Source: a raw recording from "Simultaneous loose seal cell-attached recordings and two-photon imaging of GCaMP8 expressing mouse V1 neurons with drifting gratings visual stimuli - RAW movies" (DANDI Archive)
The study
The authors express jGCaMP8 or comparison calcium sensors by AAV (synapsin promoter) in layer 2/3 of mouse primary visual cortex, and test how quickly and reliably fluorescence reports action potentials.

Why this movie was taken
It is one of many recordings made to pair imaging with spikes; it was not chosen for what it shows and may be uneventful. Lightly anaesthetised mouse 471993, about 100 µm deep; cell bodies and neuropil express jGCaMP8f (brighter when calcium rises). A loose-seal pipette records spikes of one putative pyramidal neuron, about 49% from the left and 56% from the top of each panel. Top: fluorescence. Bottom: dF/F against each pixel's 25th percentile in this clip, so steady brightness is removed; dim pixels damped. Full-field gratings (0.05 cycles/degree, 1 Hz) shown to the opposite eye: 90° 0.0-0.9 s, 135° 2.9-4.8, 180° 6.9-8.9, 45° 10.9-12.9, 315° 14.9-16.9, 45° 18.9-20.9, 135° 22.9-24.9, 90° 26.9-28.9, 45° 30.9-32.8. Acquired at 122 Hz, 20 frames averaged into each (about 0.16 s), so faster changes are blurred; 201 frames, 0-32.79 s. Pixels 0.39 µm. Smoothed; no motion or bleaching correction; orientation may be rotated or mirrored.

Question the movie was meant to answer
Does fluorescence change in the recorded neuron and surrounding tissue, when and where, and how does this relate to spikes and gratings?

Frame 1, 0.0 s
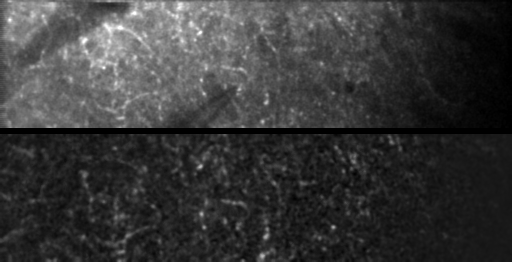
Layer 2/3 pyramidal neurons in visual cortex combine thalamic and local synaptic input and spike when edges of a preferred orientation drift through their receptive field. Each spike opens voltage-gated calcium channels in the soma and dendrites, and spikes reaching axonal boutons admit calcium there too. jGCaMP8f binds that calcium and brightens, then dims as pumps and buffers clear it. In neuropil the signal mixes many axons and dendrites, and active synapses can also add calcium through NMDA receptors. The gratings test which structures respond to which direction, while the pipette, its dark shaft ending beside the putative pyramidal cell, supplies the spikes.

At this moment, with the 90° grating on, the tissue shows sparse, local calcium elevation rather than a field-wide response. Thin branching processes, probably dendrites, and scattered puncta, probably boutons or spines, stand above their own low baseline. They include a forked process left of the pipette and a short curved one near its tip. No soma stands out as strongly active, including at the recorded site. A blood vessel excludes sensor along its dark track. One frame cannot separate a grating response from ongoing activity, and slight tissue shift or early unbleached sensor could also lift these bright structures.

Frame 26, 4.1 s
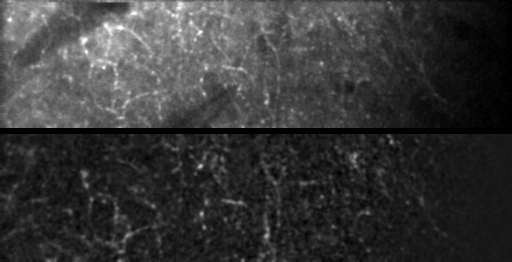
Individual neurites, rather than the whole tissue, change their calcium over this interval. Late in the 90° grating, long, nearly straight parallel processes on the far side from the vessel brightened together over tens of micrometres at 0.7 s and were back near baseline within about 0.2 s. Brightening along the full length suggests spikes travelling through branches, probably of one cell, rather than input at a single synapse.

Around the onset of the 135° grating, the branched arbor between vessel and pipette began to brighten. It peaked near 3.6-3.8 s and was still raised at 4.1 s, showing more of its loops, while a long thin process beyond the pipette tip became continuous. The vessel and the background texture keep their position and focus, so calcium entry is likely. The timing fits a visual response, but the same arbor also rose near 2.0 s with no grating on, so spontaneous firing is at least as likely.

The pipette records no spikes from the recorded neuron and its soma shows no transient. The short process at the pipette rises and falls with the arbor, so much of its changing brightness is probably calcium rather than drift or bleaching.

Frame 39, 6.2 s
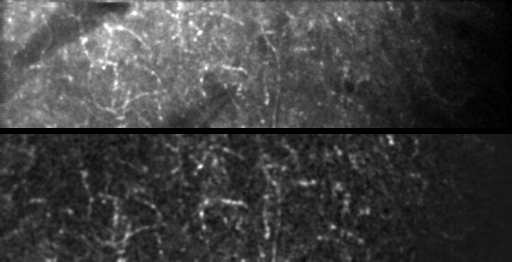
Many neurites across the field fire together in the blank, about a second after the 135° grating ends. They first dim to a low point near 5.1 s, then rise from about 5.7 s. The arbor between vessel and pipette, the beaded process beyond the pipette tip and the short process at the tip are faint at 5.2-5.6 s and strong at 5.9 and 6.2 s. Over the same seconds the vessel, the steady dendrite beside it and the quiet background texture keep their position and focus, so calcium entry explains the brightening better than tissue movement. With no grating on, this is probably a spontaneous burst of network activity, known in lightly anaesthetised cortex, although a delayed offset response is possible.

An oblique process beside the pipette follows its own schedule. It brightens at 5.6 s, ahead of its neighbours, and is back at baseline 0.16 s later as they brighten, probably after its own spikes. The recorded neuron stays out of the burst: the pipette records no spikes from it here, and its soma shows no transient.

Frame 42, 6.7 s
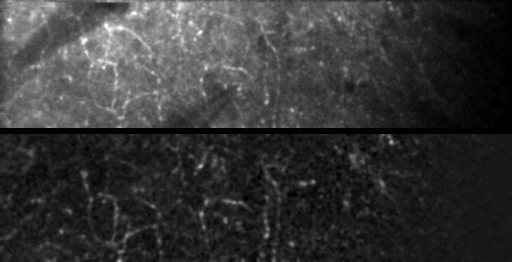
One neurite beside the pipette produces a brief calcium transient in the blank, before the 180° grating starts at 6.9 s. Its oblique segment is weak at 6.2 s, bright at 6.4 s, faint at 6.6 s and nearly gone at 6.7 s. The beaded branch alongside stays almost unchanged, so tissue movement explains this poorly. Rapid calcium entry and clearance, probably from one spike or a short burst, fits better, and jGCaMP8f is known to decay this fast. It is the same process that brightened at 5.6 s, active again without a grating. It appears to join the curved process that ends near the recorded site, but the pipette records no spikes at either time and the recorded soma shows no transient, so it probably belongs to another cell.

Elsewhere, neurites dim together by 6.7 s as the burst ends and calcium is cleared. A loop in the arbor and a straighter far-side process stand out as others fade. The tissue holds its position and focus, so these are probably branches that fired later or cleared more slowly.

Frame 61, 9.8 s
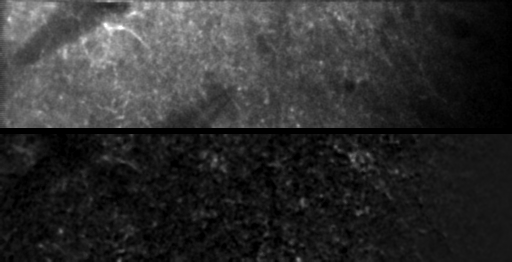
The recorded neuron fires during the 180° grating, while the neurites of the earlier burst fall quiet. The pipette records nine spikes at 7.1-7.6 s, starting about 0.2 s after onset, and two at 8.1 s. The soma at the pipette tip brightens by about 7% relative to its surroundings from 7.2 to 7.7 s and is back at baseline by 8.0 s; the later pair leaves no distinct rise. So small a signal from nine spikes suggests that the focal plane only partly cuts this soma. The timing suits a visual response. The looping arbor, the beaded process beyond the pipette and the descending branch beside it have mostly faded by 7.1 s, as pumps and buffers clear calcium from the burst.

Other activity during the grating is patchy. An arched process above the pipette brightens from 7.2 s, strongest near 7.5 s, and a knot of puncta stays visible. Both were faintly present before onset, so their visual drive is unproven. At 8.9 s, as the grating ends, a compact spot beside the vessel flashes for about 0.16 s while its surroundings hardly change; the same spot flashed at 4.6 s. That favours a brief local calcium rise, perhaps in a dendritic swelling or a large bouton.

By 9.8 s nearly all the tissue is at its dimmest. The curved dendrite by the vessel remains bright in raw fluorescence with little dF/F, so its brightness is mostly steady baseline.

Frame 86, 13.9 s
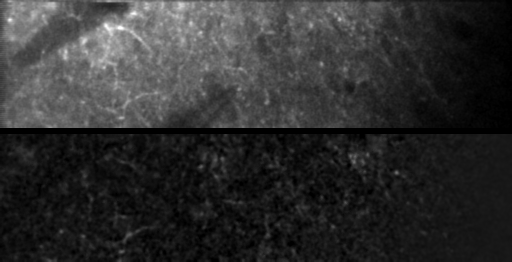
Many neurites fire together again without a grating. At 10.5 s, before the 45° onset, the looping arbor, the short process at the pipette tip and the beaded process beyond it carry high calcium, and most have faded by 11.1 s. The steady dendrite by the vessel hardly changes, so calcium entry is likelier than depth movement. Recurrence in a blank favours spontaneous network activity for the earlier burst too.

The recorded neuron then fires during the 45° grating. The pipette records six spikes at 11.8-12.0 s, about 0.9 s after onset, and the soma at the pipette tip brightens throughout at 12.0-12.1 s, by about 16% over its surroundings, then returns to baseline by 12.6 s. Tissue position is steady and the surrounding neuropil does not rise, so this is calcium entering with the spikes. Visual drive is plausible but one presentation cannot establish it. At 11.8 and 12.6 s a rim brightens around a dark oval beyond the pipette, probably a sensor-poor cell body that shifted slightly.

At 13.3 s, after the grating, a rounded body on the far side, probably a soma, brightens as a whole and drops most of the way back 0.16 s later, consistent with spikes. A forked dendrite between vessel and pipette brightens from 13.6 s and is still visible at 13.9 s, so different cells probably fire in turn.

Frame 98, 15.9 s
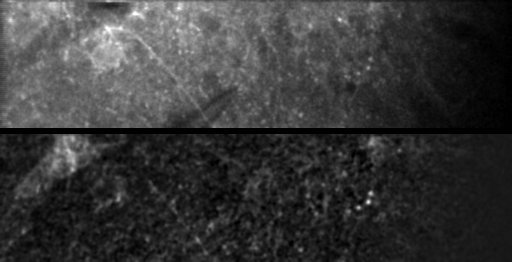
The tissue shifts between 15.6 and 15.9 s, about a second into the 315° grating, so most of the new signal is anatomy rather than calcium. The vessel's dark lumen fills with neuropil, which calcium entry cannot do because the lumen holds no sensor. The steady dendrite beside it now appears as a long, straight process running toward the pipette, so a deeper or shallower stretch of it has probably come into the focal plane. A breath or body movement under light anaesthesia is a likely cause. The row of bright far-side puncta, probably boutons on one axon, arrives with the shift, so its activity is unproven.

Before this, the vessel holds still and calcium changes are easier to trust. The forked dendrite fades by about 14.6 s as calcium clears. Shortly after 15.2 s, about 0.3 s after grating onset, a branched far-side neurite brightens along its length and is back at baseline by 15.4 s, consistent with spikes, perhaps visually driven. The recorded neuron fires a single spike at 15.3 s, within the same 0.16 s, which could be coincidence or shared drive. Its own soma shows no clear transient, so one spike is not resolved in this plane.

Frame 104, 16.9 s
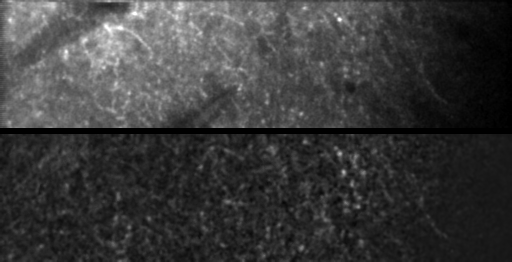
The tissue stays displaced through most of the second half of the 315° grating, then swings back. Neuropil fills the vessel lumen most fully around 16.2-16.4 s, recedes by 16.7 s, and the dark lumen is restored at 16.9 s, with the tissue still moving. The long process toward the pipette shortens to the familiar curved dendrite, and a rounded, soma-like body beneath it breaks up into neuropil. That reversal confirms anatomy passing through the focal plane. A displacement held for about a second suits a body movement or a deep, slow breath better than a quick one.

The row of far-side puncta fades as the tissue returns, so it probably belonged to the displaced plane. At 16.9 s, as the grating ends, a different cluster of far-side puncta stands out, perhaps boutons with raised calcium, and a long curved neurite beyond them sharpens. Incomplete return could still contribute. The pipette records one spike at 16.8 s, but the recorded soma shows no clear transient, and a single spike would be hard to resolve while the plane is moving.

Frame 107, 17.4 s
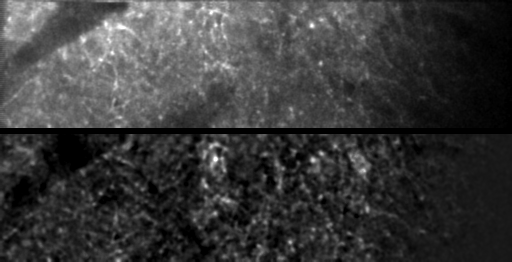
The tissue does not come to rest after the 315° grating but moves on past its usual plane, so most of the change here is again anatomy. By 17.2 s the vessel lumen is wider and darker than its own baseline, the reverse of its earlier filling with neuropil, and it stays that way at 17.4 s. As the sensor-free lumen has no calcium signal to lose, a wider or less covered stretch of vessel has probably entered focus. The curved dendrite beside it gives way to a branched arbor with a descending process, while the pipette shaft loses its sharp edges. Overshoot after a body movement or deep breath would explain this, with 16.9 s as a passage through the usual plane.

The looping processes and bright punctum above the pipette, and a rounded, soma-like far-side body, strengthen with this shift. Calcium may contribute, but cannot be separated here. The recorded soma loses its contrast with its surroundings, so it is out of focus; the pipette records no spikes from it in this interval.

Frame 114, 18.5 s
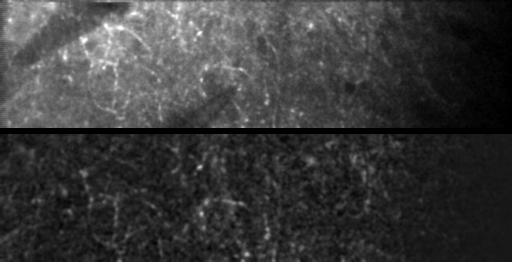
A cell body on the far side fires in the blank after the 315° grating. Its rounded soma is indistinct at 17.4 s, bright throughout at 17.5 s, dimmer at 17.7 s and nearly gone by 18.0 s, while the displaced vessel and neighbouring neurites hardly change. Tissue movement therefore explains it poorly. Calcium entry during one or a few spikes, then rapid clearance, fits better. The fainter ring-like body beside it persists until the plane moves, so that one is probably displaced anatomy.

The tissue holds its displaced position until about 18.2 s. By 18.5 s it is near its usual plane: the vessel regains its baseline darkness and the loops above the pipette fade. The familiar arbor, the arch at the pipette tip and the beaded process return above their low baselines. The same set brightened in the earlier bursts, so calcium may contribute, but refocusing alone could reveal them. The recorded neuron fires no spikes here, and its soma is out of focus until the plane returns.

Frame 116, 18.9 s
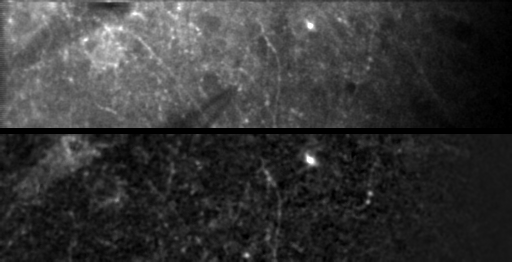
The tissue moves again, back toward the plane it held during the 315° grating. Neuropil starts to veil the vessel lumen at 18.7 s and fills most of it by 18.9 s. The familiar arbor and the arch at the pipette tip fade, the steady dendrite lengthens toward the pipette, and the rounded, soma-like body beneath it returns. That repeat supports fixed anatomy being carried through focus by body or breathing movement, and makes refocusing the likelier reason for the arbor's return at 18.5 s. The smooth neurite beyond the pipette may also owe its clarity to this shift.

One compact far-side structure probably does gain calcium. It is a faint spot at 18.5 and 18.7 s, then flares far above its neighbours at 18.9 s, perhaps a dendrite in cross-section or a swelling. Movement could still contribute. The 45° grating is only just starting, so visual drive is doubtful. The recorded soma shows no clear transient.

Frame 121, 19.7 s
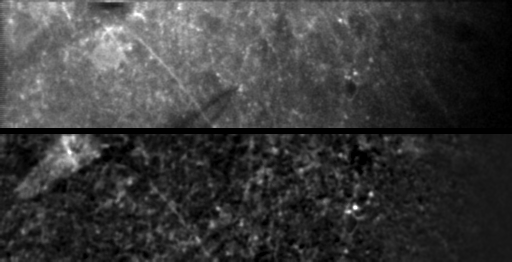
The tissue completes most of its move into the displaced plane by about 19.2 s and creeps only slightly further through the first 0.8 s of the 45° grating, so the broad changes are again anatomy. Neuropil and a bright process fill the vessel lumen, and the steady dendrite extends straight to the pipette shaft. The rounded body beneath it, probably a soma, looks fuller but gains little dF/F over its extent, so it need not be firing.

The compact far-side structure loses most of its signal by 19.0 s and is gone by 19.2 s. Fast calcium clearance fits, although the plane was still moving. The smooth neurite beyond the pipette fades more gradually, by calcium clearance or loss of focus.

A better candidate for activity during the grating is a pair of puncta beside the dark oval, probably boutons. They strengthen from 19.3 to 19.7 s while the vessel and dendrite hold nearly steady and the neighbouring punctum changes little. Visual drive is possible, though slow refocusing could add to so gradual a rise. The recorded neuron also fires, with three spikes at 19.1 s, but its soma rises at most about 4% over its surroundings at 19.2 s, no more than movement produces elsewhere.

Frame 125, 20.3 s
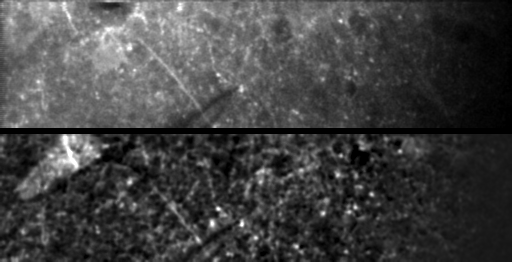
The tissue keeps creeping within its displaced position during the 45° grating, so most of the gradual change is still anatomy. The process crossing the vessel lumen strengthens steadily from 19.8 to 20.3 s while neuropil continues to fill the lumen. The long straight dendrite grows thicker midway but loses its stretch beyond the pipette shaft, as expected if a tilted process slides through focus. The soma beneath it becomes flatter and dimmer, with no sign of firing.

The puncta beside the dark oval hold until 19.8 s, then fade by 20.2 s as the oval itself loses contrast. The sensor-poor oval cannot lose calcium signal, so loss of focus probably adds to any calcium clearance.

Puncta around the pipette tip, and a thin beaded neurite leading to them, emerge from 20.0 s. They are probably boutons or spines, but slow refocusing explains them as well as visual drive does. The recorded neuron fires two spikes at 19.9 s, within this 45° grating. Its soma region gains about 6% over its surroundings at 20.0 s, but a process crossing it comes into focus with the slide, so a spike-driven rise is possible rather than shown.

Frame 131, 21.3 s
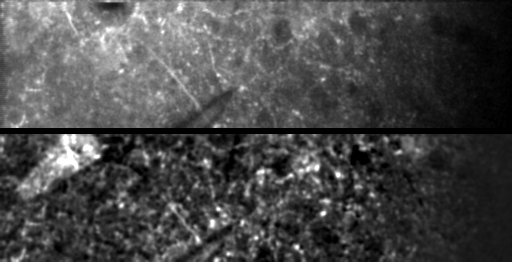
The tissue rests almost still in its displaced plane through the last 0.6 s of the 45° grating, then starts to slide again between 21.1 and 21.3 s, after the grating has ended. The soma beneath the straight dendrite loses its outline and the dendrite's vessel-side stretch fades, while curved neurites emerge on the near side, below the vessel. Neuropil still fills the vessel lumen, so this is not a return to the usual plane.

Neuropil beside the dark oval, and the thin process along its edge, may also gain calcium. They fluctuate weakly from 20.3 s, rise at 21.1 s while the soma is still in focus, and strengthen by 21.3 s. Clustered synaptic or axonal activity is possible, but the slide could produce the later rise.

The puncta left of the pipette tip persist for about a second. Because jGCaMP8f decays quickly, steady brightness in this plane is likelier than one transient. The recorded soma shows no clear transient.

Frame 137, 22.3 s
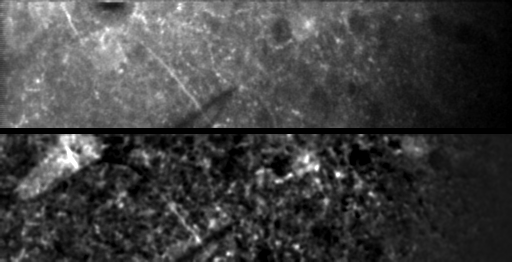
The tissue creeps on slowly through the blank, still in its displaced plane, and neuropil keeps filling the vessel lumen. The straight dendrite regains its stretch toward the vessel, while the curved neurite at the near-side edge loses its hook. The two puncta beyond the pipette tip weaken over about 0.7 s, the lower one almost gone by 22.3 s. That is slow for clearance of a single jGCaMP8f transient, so loss of focus probably contributes.

The patch beside the dark oval gathers into a rounded, soma-sized body, so my description of it as neuropil may have been too simple; it could be a cell body coming into focus. Its upper part brightens most at 22.3 s while the thin process along the oval's edge stays nearly constant. A local calcium rise, perhaps from spikes, may therefore add to the refocusing, and no grating is on to drive it. The recorded soma shows no clear transient.

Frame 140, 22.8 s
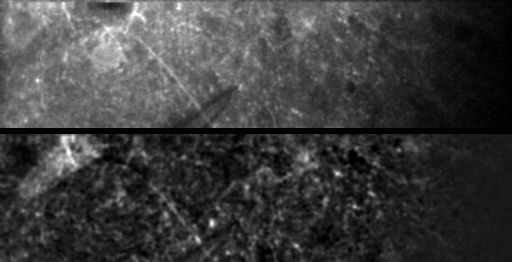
The tissue starts sliding again in the blank before the 135° grating, and most of the change is anatomy passing through focus. The soma beneath the straight dendrite regains a rounded outline by 22.8 s but gains little dF/F, so there is no sign of firing. A branching process near it develops a hook, and the dendrite shows more of its vessel-side stretch. Neuropil still veils the vessel lumen, though less strongly, so the tissue may be starting back toward its usual plane.

The soma-sized patch beside the dark oval fades from 22.5 s, together with the process along the oval's edge and the oval's own contrast. Shared fading favours defocus and weakens my suggestion of a calcium rise there.

A punctum beside the pipette tip, probably a bouton or spine, sharpens by 22.6 s and stays bright while most neighbours dim. Local calcium entry is possible, but a thin oblique process emerges nearby, so refocusing is as likely. The recorded soma shows no clear transient.

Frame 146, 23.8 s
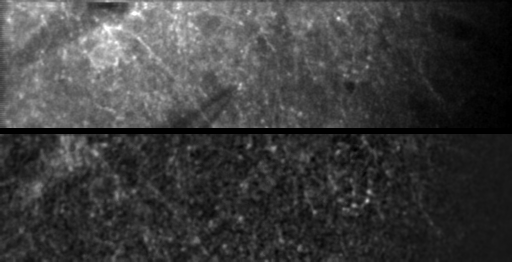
The tissue slides partway back toward its usual plane as the 135° grating starts at 22.9 s. The vessel's dark lumen re-emerges by 23.4 s as neuropil clears from it, and the straight dendrite loses its stretch near the pipette. The soma beneath it persists, now as a bright rim around a dimmer centre. This suggests the focal plane cuts through its middle, with cytosolic sensor surrounding the nucleus. The rim gains little dF/F, so there is no sign of firing.

The best candidate for a visual response is a curved row of far-side puncta, probably boutons on one axon. They strengthen from 23.0-23.1 s, are bright at 23.3-23.4 s and remain, somewhat weaker, at 23.8 s. Repeated spikes could sustain their calcium, but their rise coincides with the slide, so refocusing remains possible.

The punctum beside the pipette tip fades by 23.6 s along with the nearby dendrite, which favours defocus over local calcium clearance. The recorded soma shows no clear transient.

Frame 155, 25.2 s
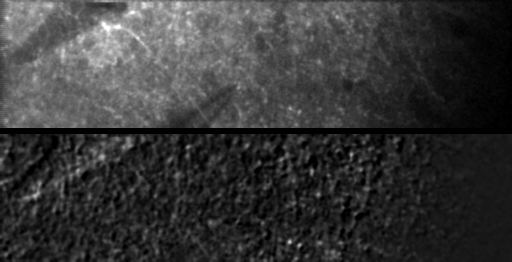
The tissue makes two unequal excursions instead of sliding steadily. At 24.3 s it jerks sideways by about 1.1 µm and is back within about 0.2 s; from 24.6 s it then drifts the same way more slowly, reaching about 0.8 µm by 25.2 s, just after the 135° grating. Each excursion also brings it nearer its usual plane, darkening the vessel lumen and shortening the straight dendrite to its familiar curved stretch. Paired bright and dark edges along the vessel and throughout the neuropil mark the sideways displacement, which calcium would not produce. One quick and one slow excursion do not show a breathing rhythm, which in isoflurane-anaesthetised mice runs at about 75-97 breaths per minute (PMC4858227), so a body movement is likelier.

The far-side row of puncta, probably boutons, nearly vanishes with the jerk and returns at 24.6 s, so position accounts for that dip. Its final weakening, from 24.9 s, coincides with both the end of the grating and the drift, so calcium clearance and loss of focus cannot be separated.

The curved far-side neurite brightens along its length at 23.9 s while the vessel and puncta hold nearly steady, and is close to baseline by 24.6 s. Spikes during the grating could explain this. Puncta beyond the pipette, on the near side, stand out by 25.2 s, with movement equally likely. The recorded neuron fires no spikes and its soma shows no transient.

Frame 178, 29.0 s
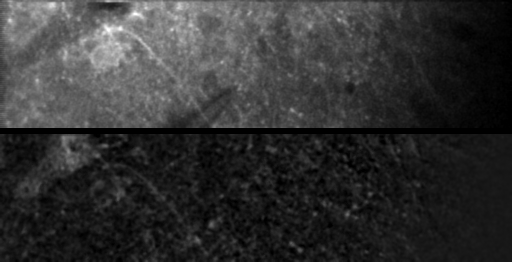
Far-side puncta, probably boutons, follow the 90° grating (26.9-28.9 s). They brighten about 0.2 s after onset, stay raised with fluctuations throughout it, and fall back to baseline by about 29.2 s, once it ends. Over the same time the tissue drifts smoothly in one direction, which does not produce such an on-and-off course. They also stayed dim near 26.4-26.7 s, when the tissue had returned almost to the position where they were bright at 24.6 s during the 135° grating. Calcium entry with repeated, visually driven spikes is therefore likely, and it strengthens the case that the same group responded to the 135° grating.

The drift itself starts before the grating and outlasts it, so it is probably mechanical. The tissue eases back from its sideways excursion, whose paired edges weaken by 25.9 s and are nearly gone by 27.2 s, and slides into the displaced plane. The straight dendrite lengthens to the pipette by 27.7 s, and neuropil veils the vessel lumen progressively to 29.0 s. The soma beneath the dendrite regains its full outline as a faint ring in dF/F, which fits its sensor-filled cytoplasm refocusing better than firing.

At 26.7 s, just before onset, the branched far-side neurite that flashed near 15.2 s brightens again along its length and is mostly gone 0.16 s later, probably with spontaneous spikes. The recorded neuron fires none, so that neurite probably belongs to another cell. The recorded soma shows no transient.

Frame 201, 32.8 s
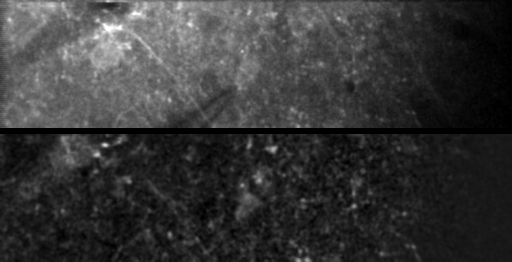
The recorded neuron shows its largest calcium transient during the closing 45° grating (30.9-32.8 s). The pipette records 17 spikes from 31.0 to 32.1 s and four more at 32.5-32.7 s. The triangular soma at the pipette tip is indistinct at 30.8 s, faint at 31.2 s and bright throughout at 31.5 s, about 40% up relative to its surroundings. It dims by 32.0 s, brightens again at 32.1 s and is still raised at 32.8 s. The vessel, straight dendrite and the soma beneath it hold steady over the rise, so calcium entry with spikes explains it, and fast sensor decay lets the signal follow separate clusters of spikes. Firing starts about 0.1 s after onset, and both earlier 45° gratings also evoked spikes, six and five, so visual drive is likely but its strength varies. A ring-like cell body next to it brightens briefly at 31.2, 31.8 and 32.8 s, probably with spikes of its own.

The far-side puncta that followed the 90° grating light up again from about 31.0 s, with the tissue still, and stay bright almost to the end. Having been dim in the preceding blank in the same plane, they are probably visually driven boutons. The branched far-side neurite flares once more at 30.8 s, around grating onset but before the recorded neuron's first spike, so it probably belongs to another cell. By 32.8 s the vessel lumen is clearing, so movement may alter the last frames.

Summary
Layer 2/3 neurons turn synaptic input into spikes. Each spike admits calcium through voltage-gated channels, and jGCaMP8f brightens until pumps and buffers clear it. In this movie activity was sparse and brief, carried by individual neurites, puncta and a few somata. Many neurites brightened together in blanks at 5.7-6.6 and near 10.5 s with the tissue still, probably spontaneous network bursts. A neurite beside the pipette flashed at 5.6 and 6.4 s, and far-side somata at 13.3 and 17.5 s, also in blanks. From 15.7 s the tissue repeatedly shifted through focus: neuropil veiled the sensor-free vessel lumen and a curved dendrite lengthened into a straight one (compare 13.9 with 22.3 s). Much of the later dF/F is therefore anatomy. The recorded neuron's soma brightened three times with its spikes: weakly at 7.2-7.7 s (180° grating), clearly at 12.0-12.1 s (45°) and most strongly from 31.2 s to the end (45°). A group of far-side puncta followed the later gratings.

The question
The movie largely answers this for the recorded neuron. Its soma rose by about 7%, 16% and 40% relative to its surroundings with bursts of 9, 6 and 17 spikes, and in the last grating it brightened again with separate clusters of spikes. Single spikes at 15.3 and 16.8 s left no clear signal, and two or three spikes at 19.1 and 19.9 s could not be told from movement. All 45 spikes fell within gratings, which filled about half the clip: 32 during the three 45° presentations (6, 5 and 21), 11 during 180°, two during 315° and none during 90° or 135°. Visual drive, probably favouring 45°, is therefore likely, though each direction was shown only one to three times. In the surrounding tissue, far-side puncta rose with the 90° grating at 26.9 s and the 45° grating at 30.9 s and were dim in the blanks around them; rises with the 45° grating at 18.9 s and the 135° grating at 22.9 s fit but overlap with movement. The bursts at 5.7-6.6 and 10.5 s, and the somata at 13.3 and 17.5 s, came without gratings. Averaging over 0.16 s blurs single events, and silence in other cells does not prove absence of spikes.

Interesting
1. Neurites fired together in blanks (5.7-6.6 and 10.5 s) while the recorded neuron stayed silent. This could be spontaneous, synchronised network activity, typical of light anaesthesia, that did not recruit every cell. I am fairly confident that both were calcium, because tissue position held. Recording local field potential or EEG alongside imaging would test the network origin.

2. Far-side puncta stayed bright through gratings of different directions and dimmed within about 0.3 s of the end of the 90° grating. They could be boutons of a broadly tuned axon, or of several axons. Confidence is good for visual drive at 26.9 and 30.9 s and lower earlier, when the tissue was moving; their identity is a guess. Motion-corrected imaging with many randomised directions, and tracing of the axon, would test it.

3. The recorded soma's signal did not scale simply with spike count: nine spikes at 7.1-7.6 s gave a smaller rise than six at 11.8-12.0 s. Spacing of the spikes and how much of the soma lay in focus could both explain this. Confidence in a cause is low. Comparing spike bursts at the original 122 Hz, with a calcium-insensitive label to report focus, would decide.

